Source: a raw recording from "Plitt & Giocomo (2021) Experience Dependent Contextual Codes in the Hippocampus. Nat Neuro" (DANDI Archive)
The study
The authors image hippocampal CA1 while head-fixed mice run virtual linear tracks whose appearance is blended between two extremes (morph 0 and 1), and ask how prior experience shapes the way CA1 represents position and context. Rare morph mice trained largely on the extremes; frequent morph mice saw all morphs equally often.

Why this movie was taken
It is one excerpt of many sessions, not chosen for what it shows. Awake female frequent morph mouse F5 (CaMKII-cre hemizygous), CA1 pyramidal layer, two-photon through an implanted cannula. Excitatory neurons express GCaMP6f (AAV1-CAG-FLEX), brighter as calcium rises with firing. Left: fluorescence. Right: same field, rise above each pixel's clip median divided by local noise; active cells are bright spots, fine speckle is noise. 140 frames, 0 to 44.95 s, about 0.32 s apart, each averaging 5 raw frames, rigidly aligned and smoothed over neighbouring frames, so fast events are blurred; steady activity is hidden at right. Scale not recorded; the picture may be rotated or mirrored. Lap 26 (morph 0.5) 2.8-20.2 s; lap 27 (morph 0.5) 31.2-43.9 s; reward 37.1 s (249 cm). Licking 1.2-1.9, 3.0-3.7, 12.0-17.7, 36.4-39.1 s. Running is slow at 0-2, 12-16 and about 36-38 s.

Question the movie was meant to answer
Which cells become active, when and where in the field, and how does this relate to track position, running, licking and reward?

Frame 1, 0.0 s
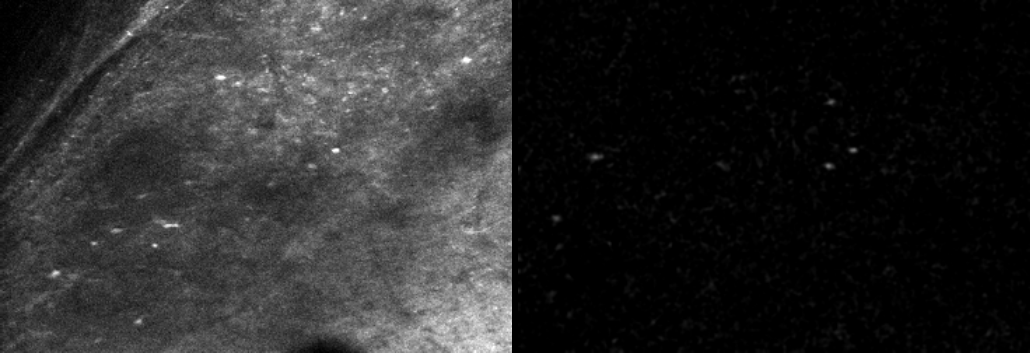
CA1 pyramidal neurons combine input from CA3 and entorhinal cortex with local inhibition so that, in a running animal, only a small fraction fire at any one place. In other work, many act as place cells, each bursting within a stretch of track, so a lap becomes a sequence of sparse, scattered cells. When the surroundings change, the set of active cells can change too (remapping). Here both laps use the midpoint morph, 0.5, familiar to this frequent-morph mouse, so the movie can test whether the same cells return at the same positions, and how running, licking and reward bear on them. GCaMP6f reports firing through calcium, with a decay that outlasts the spikes.

The mouse is now between laps and moving slowly, before its first lick, and the population is sparsely active. Only about five compact spots, probably somata, rise clearly above their own medians: a loose group of three in the upper middle and two singles toward the left. Several of the brightest spots in the fluorescence have no counterpart in the activity map, so they are probably steadily bright cells, perhaps heavily expressing ones, rather than newly firing. With no earlier frame, the active spots could be fresh bursts or decaying calcium.

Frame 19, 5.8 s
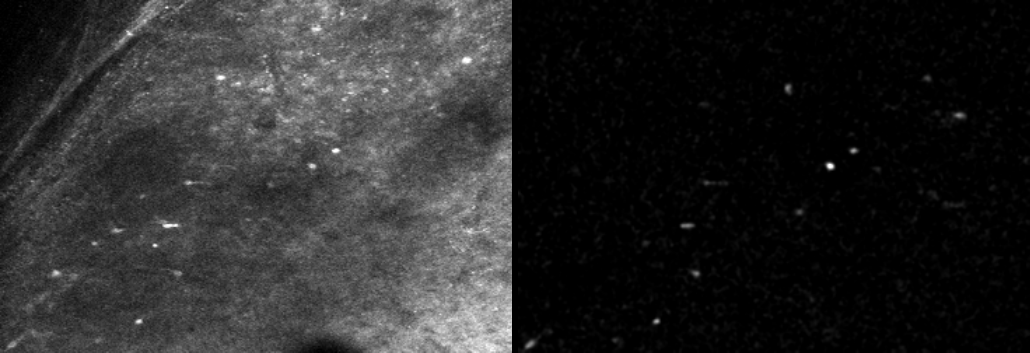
CA1 hands activity from one small set of pyramidal cells to another as the mouse moves from the gap between laps into lap 26. One cell of the upper-middle trio is already strongly active at 1.0 s, with calcium filling its branching dendrites, probably from a burst whose spikes invade them. The branches fade by 1.9 s, but the soma stays bright for seconds, longer than one brief GCaMP6f transient usually lasts, so it probably keeps firing.

A second trio cell peaks around 1.9-2.3 s, as licking stops. Around lap start the third relights and a neighbour below it joins. A bottom cell switches on abruptly at 2.9 s, within a frame of the lap's start, so entering the track may drive it. Cells toward the lower left follow, one with a long lit process at 4.9 s. By 5.8 s most are fading. This order fits place-like sequencing, but speed and licking changed too, so one lap cannot establish it.

The earlier ambiguity partly resolves: two trio cells were rising, while the third and the left-hand pair were decaying. At least two "steadily bright" cells also fire.

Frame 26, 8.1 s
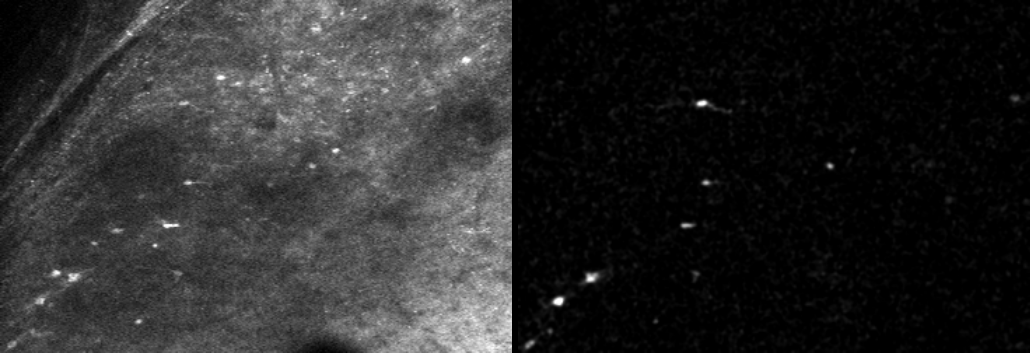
CA1 passes activity to a new group of pyramidal cells as the mouse runs further into lap 26. The central cell that dominated at 5.8 s stays strong until about 7.1 s, then fades over roughly the next second, about what GCaMP6f clearance would give once firing stops. A far-side cell brightens only briefly, around 6.1-6.5 s.

Two neighbouring lower-left cells then rise from barely detectable at 7.1 s to bright by 7.8 s, and an upper-left cell joins them by 8.1 s, its thin processes lit, probably by a burst invading its dendrites. The steep onsets and slower fading fit bursts followed by calcium decay. The lower-left pair may share input, but neighbours in CA1 often have unrelated place fields, so chance is possible.

The mouse is neither licking nor in a slow-running period, so licking cannot drive this turnover, which strengthens the place-like reading. Not every cell follows a clean handover: the elongated cell between these groups stays lit and brightens again by 8.1 s.

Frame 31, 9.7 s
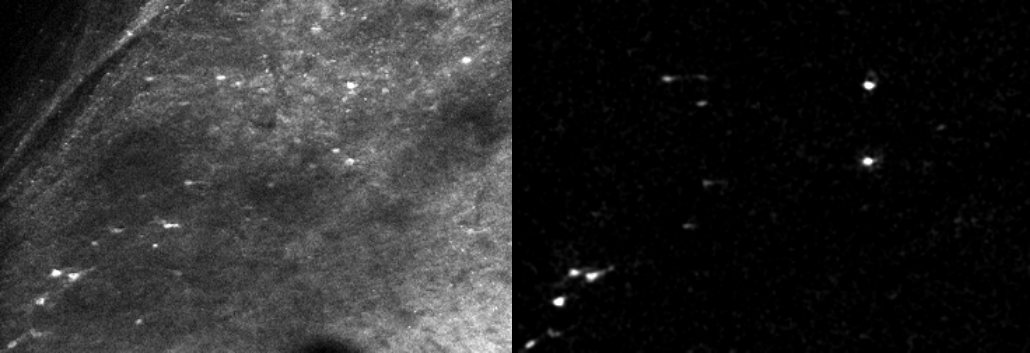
CA1 recruits another set of pyramidal cells as the mouse keeps running through lap 26, while part of the previous set shuts down. Two upper-middle cells, not detectably active at 8.7 s, appear by 9.4 s and are strongly bright by 9.7 s, the upper one slightly ahead. Such steep rises fit fresh bursts of spikes. An upper-left cell also begins to light, more weakly, with a long thin process, probably a dendrite.

The upper-left cell that was bright at 8.1 s loses its dendritic signal first and its soma fades gradually, as expected once bursting stops. The elongated cell peaks again near 8.4 s, then declines.

The lower-left group behaves differently: one cell stays bright, its partner dims until about 9.1 s and then recovers, and an adjacent cell joins. Renewed firing, rather than slow indicator decay, best explains that recovery, so these cells may have broader or overlapping fields. Licking and the slow-running period have not begun, so neither explains the turnover, though smaller speed changes might contribute.

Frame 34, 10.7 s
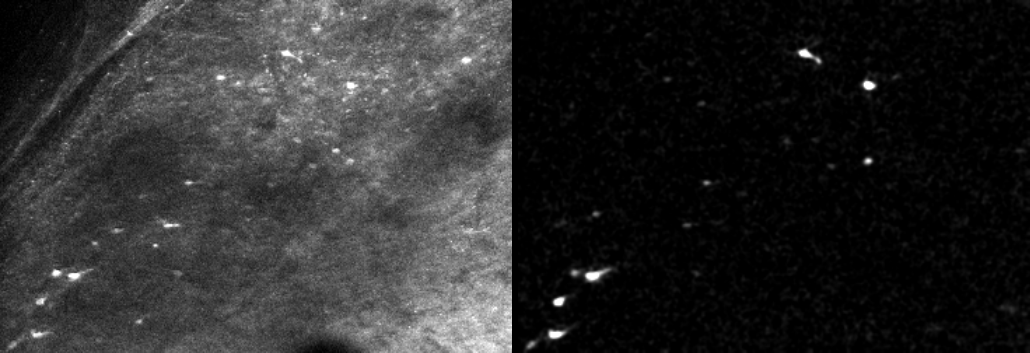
CA1 adds two pyramidal cells to the active set while several others fall silent, so the population keeps turning over as the mouse runs on. A cell at the bottom of the lower-left cluster climbs from faint at 9.7 s to bright by 10.3 s. A cell near the top of the field is first detectable at 10.3 s and saturates by 10.7 s, with a short, thick process brightening alongside its soma, probably a proximal dendrite invaded by a burst.

The two upper-middle cells, lit together at 9.7 s, now separate: the lower one fades from about 10.3 s while the upper stays bright. The upper one probably keeps firing, so similar onsets need not mean equally wide fields. The upper-left cell's weak signal was brief and is nearly gone.

In the lower left, the cell that recovered strengthens, its immediate neighbour dims, and the cell below them persists. Licking and slowing are still over a second away; approach-related firing remains possible.

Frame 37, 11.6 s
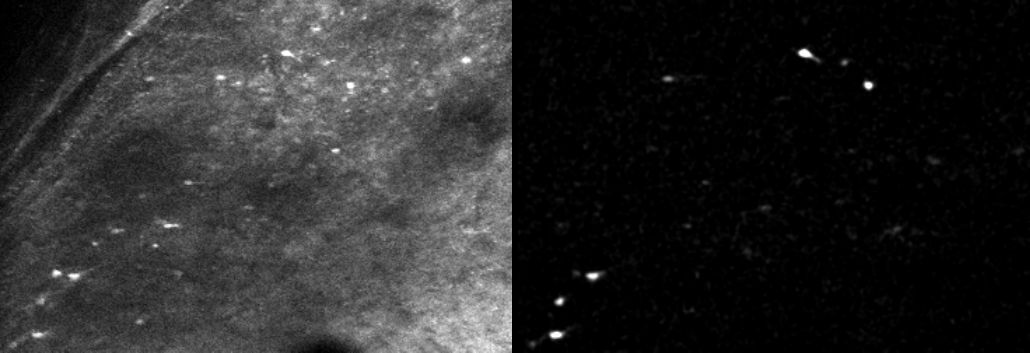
CA1 mostly lets its current active set wind down, with little new recruitment, just before licking and slow running begin at about 12 s. The top cell peaks at 11.0 s, when its proximal process is most strongly lit, then dims along with that process. Its burst has probably ended, leaving calcium to clear. The lower upper-middle cell finishes its fade by about 11.3 s. Its upper partner remains bright and declines only slightly, so it probably fired for longer.

The main lower-left cells dim to different degrees but stay bright, the bottom one hardly at all, consistent with weakening firing or slow decay from high calcium.

Two weak signals appear. A small spot between the top and upper-middle cells peaks near 11.3 s, after the top cell, so it is probably a separate neuron, though a dendrite crossing the plane is possible. The upper-left cell with the long thin process faintly relights by 11.6 s, suggesting a second, small burst. The lull may reflect position or deceleration, since mean running speed has already eased from about 36 to 28 cm/s; licking has not started.

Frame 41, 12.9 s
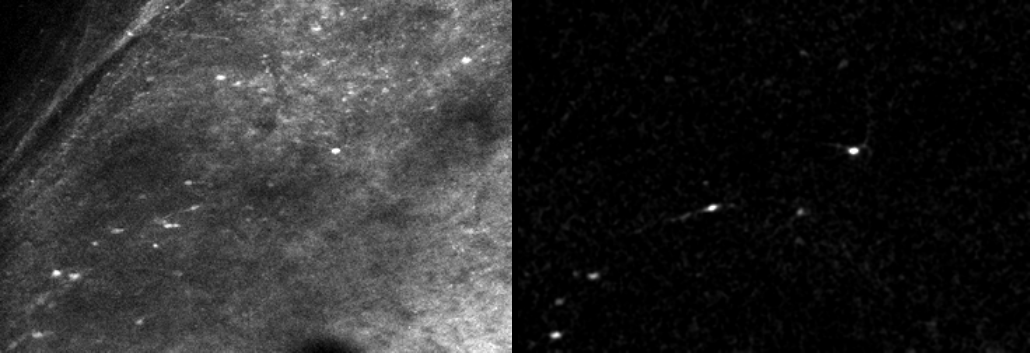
CA1 switches from its running-phase set to a small set active as the mouse slows and starts licking, and one member is not new. A cell in mid-field is barely detectable at 11.6 s and clear by 12.0 s, holds a modest level, then brightens sharply at 12.9 s with thin branches lit around its soma. This looks like weak firing followed by a stronger burst that invades the dendrites. It sits at the same site as the branching trio cell that burst at 1.0 s, when the mouse was also moving slowly, but between laps. A single place field cannot explain both episodes; slowing or licking could, as could separate fields.

A second cell, toward the lower left, goes from faint at 12.6 s to bright at 12.9 s with a long lit process, probably a dendrite.

Meanwhile the upper-middle cell is gone by 12.3 s, the top cell fades more gradually, and the lower-left cells dim, the bottom one least, all consistent with firing ending at different times. Location, at about 310-320 cm, slowing and licking coincide here. No reward is listed for this lap, so reward delivery is an unlikely trigger, though expectation remains possible.

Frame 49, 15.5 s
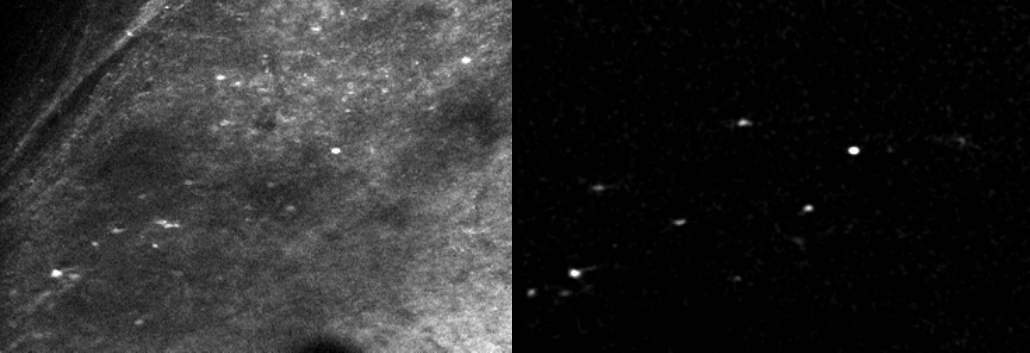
CA1 keeps turning over its active set while the mouse runs slowly and licks, but one mid-field pyramidal cell stays on throughout. Its branches light most strongly at 13.3 s and fade by 15.5 s, while its soma remains bright, so it probably keeps firing with fewer strong bursts reaching the dendrites. Sustained firing suits an animal lingering in a place field, but tracks slowing and licking equally well.

The cell with the long process behaves oppositely: bright through 13.3 s and weak by 13.9 s, as after a short burst. In the lower left, one cell climbs from faint at 12.9 s to very bright with a lit process by 14.6 s, as its neighbour fades. Below the mid-field cell, two adjoining spots overlap around 14 s, then only one persists.

At 15.2-15.5 s several scattered cells weakly light nearly together. Licking began three seconds earlier, so its onset cannot explain them; small position changes, imminent acceleration or a shared input could.

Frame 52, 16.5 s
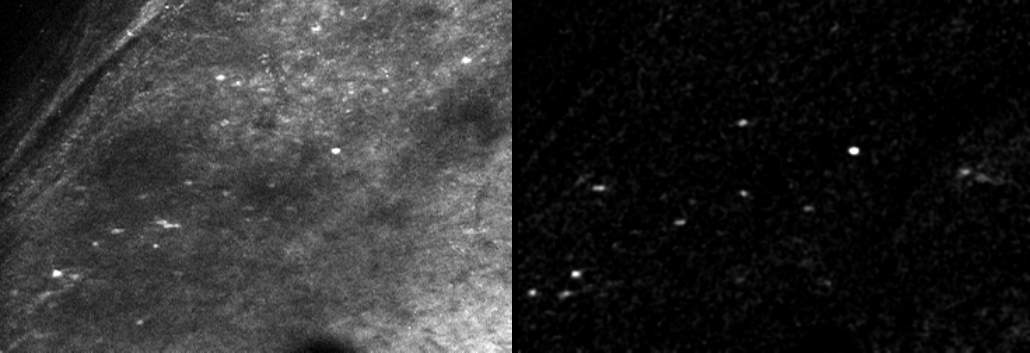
CA1 strengthens the scattered set of pyramidal cells that began lighting near 15.2 s, then lets much of it weaken as the slow-running period ends at about 16 s. The upper-middle cell and its weaker counterpart farther left brighten by 15.8-16.2 s and dim by 16.5 s, consistent with short bursts. Two lower-left cells also climb by 16.2 s. Their near-common timing could reflect shared input, a network event or small position changes; the mouse is still slow, averaging only about 17 cm/s over 16-18 s, so acceleration is a weak explanation.

The mid-field cell stays active, while the cell below it fades. The bright lower-left cell loses its lit process and its soma dims, as expected when bursting weakens.

From 16.2 s the whole field shifts briefly, displacing steady cells and tissue edges. The diffuse far-side patches appear with it, so they are probably movement or a focal change rather than firing, and a central cell first clear at 16.2 s is less certain for the same reason. The scattered cells lit before the shift, so they are not explained by it. Licking continues, so its end cannot explain these changes.

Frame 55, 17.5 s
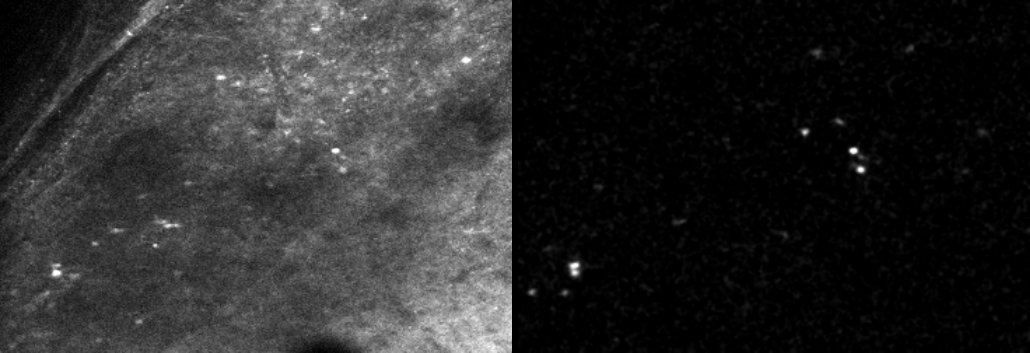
CA1 replaces most of the scattered set from 16.2 s with a few new pyramidal cells as the mouse, still licking and only slightly faster at about 17 cm/s, moves on through lap 26. The upper-middle cell is nearly gone by 16.8 s and its counterpart farther left and the central cell follow, so their shared activity was brief. The far-side patches subside as the field settles from its brief shift, which supports movement rather than firing as their source.

The new cells begin nearly together: at 17.1 s a cell beside the mid-field cell, one just above the brightest lower-left cell, and another in the upper middle are all detectable, and by 17.5 s the first two are bright. Such steep rises suggest fresh bursts. Licking is still under way, so its end cannot trigger them; position or a small speed change could.

The mid-field cell remains bright but has been declining gently since about 14.6 s, so its light now may partly be calcium clearing slowly. With speed barely changed and licking continuing, its persistence cannot yet separate slowing, licking and location.

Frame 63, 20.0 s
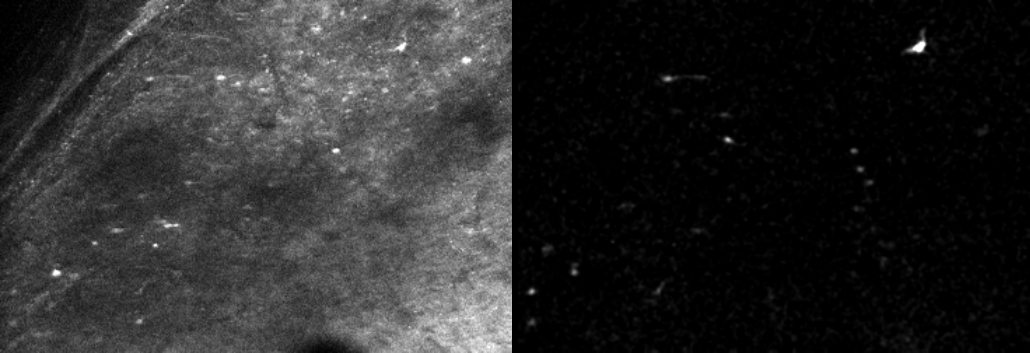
CA1 shuts down the group that was active during licking and recruits different pyramidal cells as the mouse runs the last stretch of lap 26. The lower of the two neighbouring mid-field cells intensifies by 17.8 s, when faint signal around it suggests calcium in nearby dendrites. It stays very bright through 19.1 s and is weak by 20.0 s. Its upper neighbour instead keeps declining, more clearly from about 18.4 s, while a cell to their left peaks near 18.4 s and is almost gone by 19.1 s. The lower-left pair also fades.

Licking stops at 17.7 s, so the upper cell's decline fits either leaving a place field or the end of licking. The lower cell outlasts licking by over a second, although slow calcium clearance may prolong its signal.

A central cell appears at 18.8 s. A cell near the top on the far side, not detectably active at 19.1 s, is intensely bright with two processes by 19.7 s, probably a strong burst invading its dendrites. By 20.0 s an upper-left cell lights with a long thin process; it is at the site that lit weakly at 9.7 and 11.6 s, so it is not confined to the track's end. Licking cannot drive these late recruits; end-of-track position or faster running, now about 32 cm/s, could.

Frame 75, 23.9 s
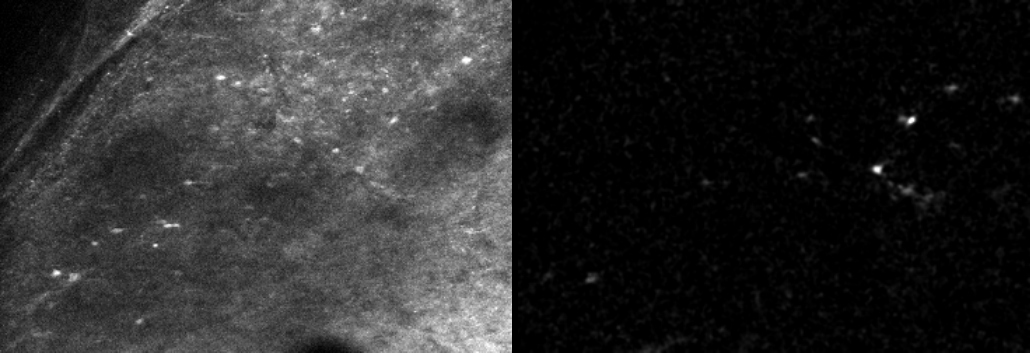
CA1 falls nearly quiet after lap 26 ends at 20.2 s, then recruits a new far-side group during the gap. The bright cell near the top on the far side loses its lit processes by 20.7 s and its soma signal by 21.3 s, consistent with calcium clearing sooner from thin dendrites than from the soma. The upper-left cell brightens until 20.7 s before fading the same way. A left-side cell with a long process lights from 20.4 s and fades by about 22.6 s, and an upper-middle cell flares briefly near 21.0 s, so turnover continues just past the lap boundary.

By 22.6-23.3 s only weak far-side signals remain. Losing the track's visual cues could remove place-related drive, but this does not prove it.

Between 23.3 and 23.9 s, two far-side cells become bright and several weaker neighbours light with them. A branching trail beside the lower cell may be its dendrites, though a diffuse patch had flared nearby at 22.0 s. The tissue around them stays steady, unlike during the brief shift at 16.5 s, so near-synchronous firing from shared input is the better reading. The mouse is running fast, about 54 cm/s, without licking, so neither licking nor slowing explains it.

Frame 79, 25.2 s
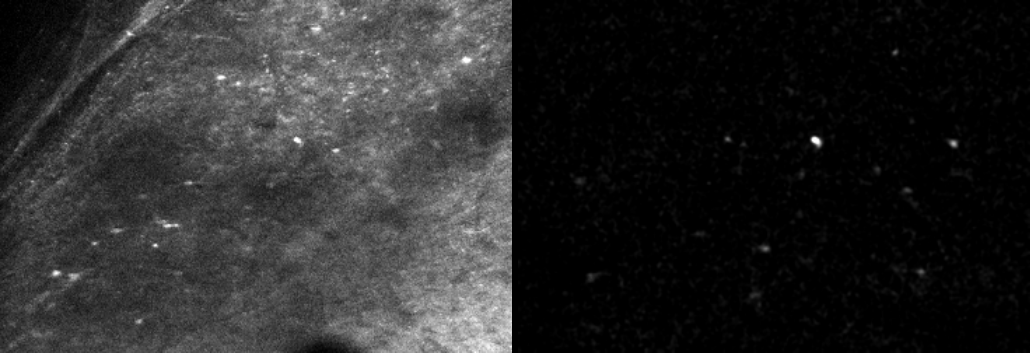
CA1 briefly widens the far-side burst of activity, then narrows it to one strongly active pyramidal cell as the gap between laps continues. The upper of the two initial cells is already fading when three others brighten by 24.3 s: two to the left and one farther out. Part of the branching trail also condenses into a compact spot that outlasts the trail, so it is probably a second soma, not just a dendrite of the lower cell.

By 24.6 s about five far-side cells are lit together, along with a distant lower-left cell that is one of the pair active at 7.8 s in lap 26. Most fade within about 0.6 s, as after short bursts, but one left-hand cell keeps climbing through 25.2 s, probably still firing. The peaks are staggered and the surrounding tissue does not move, so these are unlikely to come from a focal shift. Shared input with cell-specific firing durations fits better, though the blurred frames cannot prove it. A sharp-wave ripple, usually an event of immobility or reward consumption in other work (PMC5263253), seems unlikely because the mouse is running at about 50 cm/s.

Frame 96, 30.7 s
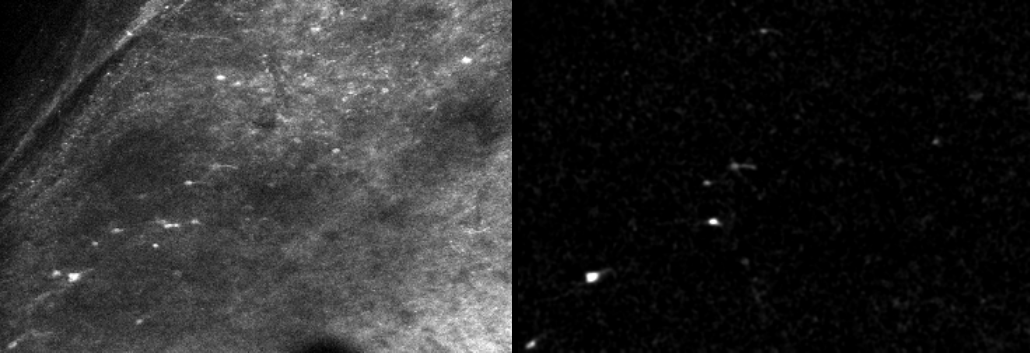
CA1 falls almost silent again, then twice recruits a mostly lower-left group that includes cells already used in lap 26, before lap 27 begins at 31.2 s. The last far-side burster of 25.2 s is no longer detectable by 26.2 s, so its firing probably ended soon after that frame.

By 27.2 s a lower-left cell, a mid-left cell with a thin process and a cell nearer mid-field are active. The mid-field one is gone by 27.8 s, while the mid-left cell peaks, its process lit, probably by a burst entering a dendrite. Several far-side cells light weakly at 28.8 s, and activity is sparse by 29.8 s.

At 30.7 s the lower-left cell returns more strongly, so it must have fired anew. A cell below the mid-left one, only faint at 27.2 s, is now bright, and another with a process appears above.

The lower-left cell, the mid-left cell and one in the lower-left corner were all active between about 5 and 12 s of lap 26. Their return while the mouse runs off the track, without licking, shows that track position is not their only drive. Shared input, anticipation or a reactivation of part of the early-lap ensemble could account for it.

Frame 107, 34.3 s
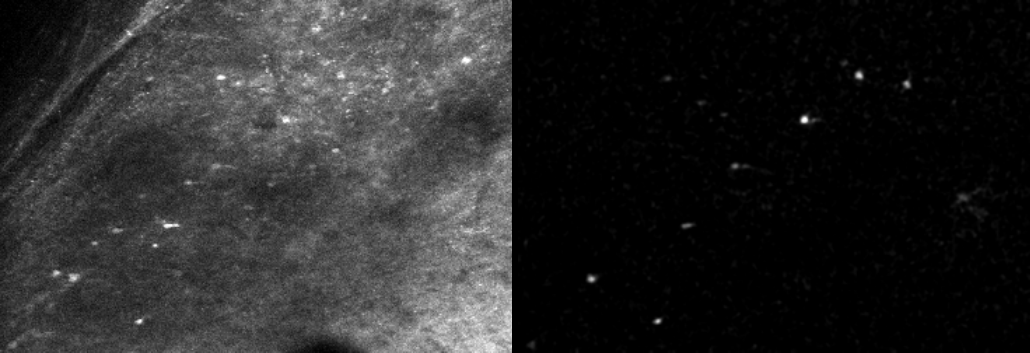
CA1 exchanges part of its pre-lap set for cells that also opened lap 26, as the mouse starts lap 27 at 31.2 s. A bottom cell switches on by 31.4 s, 0.2 s into the lap. It is the cell that switched on within a frame of lap 26's start, so this is clear evidence for a repeated response to entering the track, although two crossings cannot separate place from the appearance of the scene.

The cell below the mid-left one is almost dark by 31.4 s, so its firing probably stopped around the lap boundary. The strong lower-left cell dims gradually through 34.3 s, fitting slow clearance from high calcium, perhaps with weak continued firing.

Two other early-lap 26 cells return, but not at the same place. The upper-left cell of 8.1 s relights at 32.7 s, nearer the start of the track. The elongated cell, which peaked at 5.2 and 8.4 s, peaks once near 33.6 s, at a position between those two. A cell with a long process, lit before the lap, peaks again at 33.6 s, so it is not tied to one track position. By 34.3 s three upper-middle cells are newly bright, probably from fresh bursts. The early-lap ensemble recurs, while its order is only loosely preserved.

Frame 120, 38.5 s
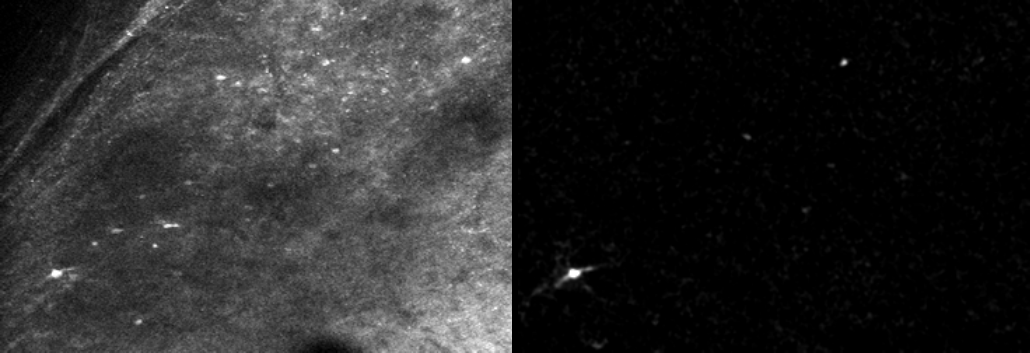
CA1 winds down its early-lap set almost completely, then recruits new pyramidal cells in quick succession around slowing, licking and reward. The upper-middle cells are gone by 35.6 s, the elongated cell is barely detectable, and the strong lower-left cell has faded.

By 36.2 s two mid-field cells are intensely bright. The lower was already faintly active at 34.9 s, so slowing and licking did not start its activity, though they may have strengthened it. The upper has mostly faded by 37.2 s, while the lower lasts until then and is nearly dark by 37.8 s.

The cell that stayed lit through slowing and licking in lap 26 remains dark here. Slowing, licking or reward alone therefore does not suffice to drive it.

After reward at 37.1 s, a top cell and a central cell peak near 37.8 s. A lower-left cell, the neighbour of the faded one, shows faint processes then and by 38.5 s fills its soma and several dendrites, probably through a strong burst. It is the lower-left cell that fired during lap 26 licking without a listed reward. It also burst at 9.4 s of that lap, near 225 cm and before licking, close to its present 250 cm. Reward is thus not required; position fits, with licking, renewed speed or reward perhaps adding to it.

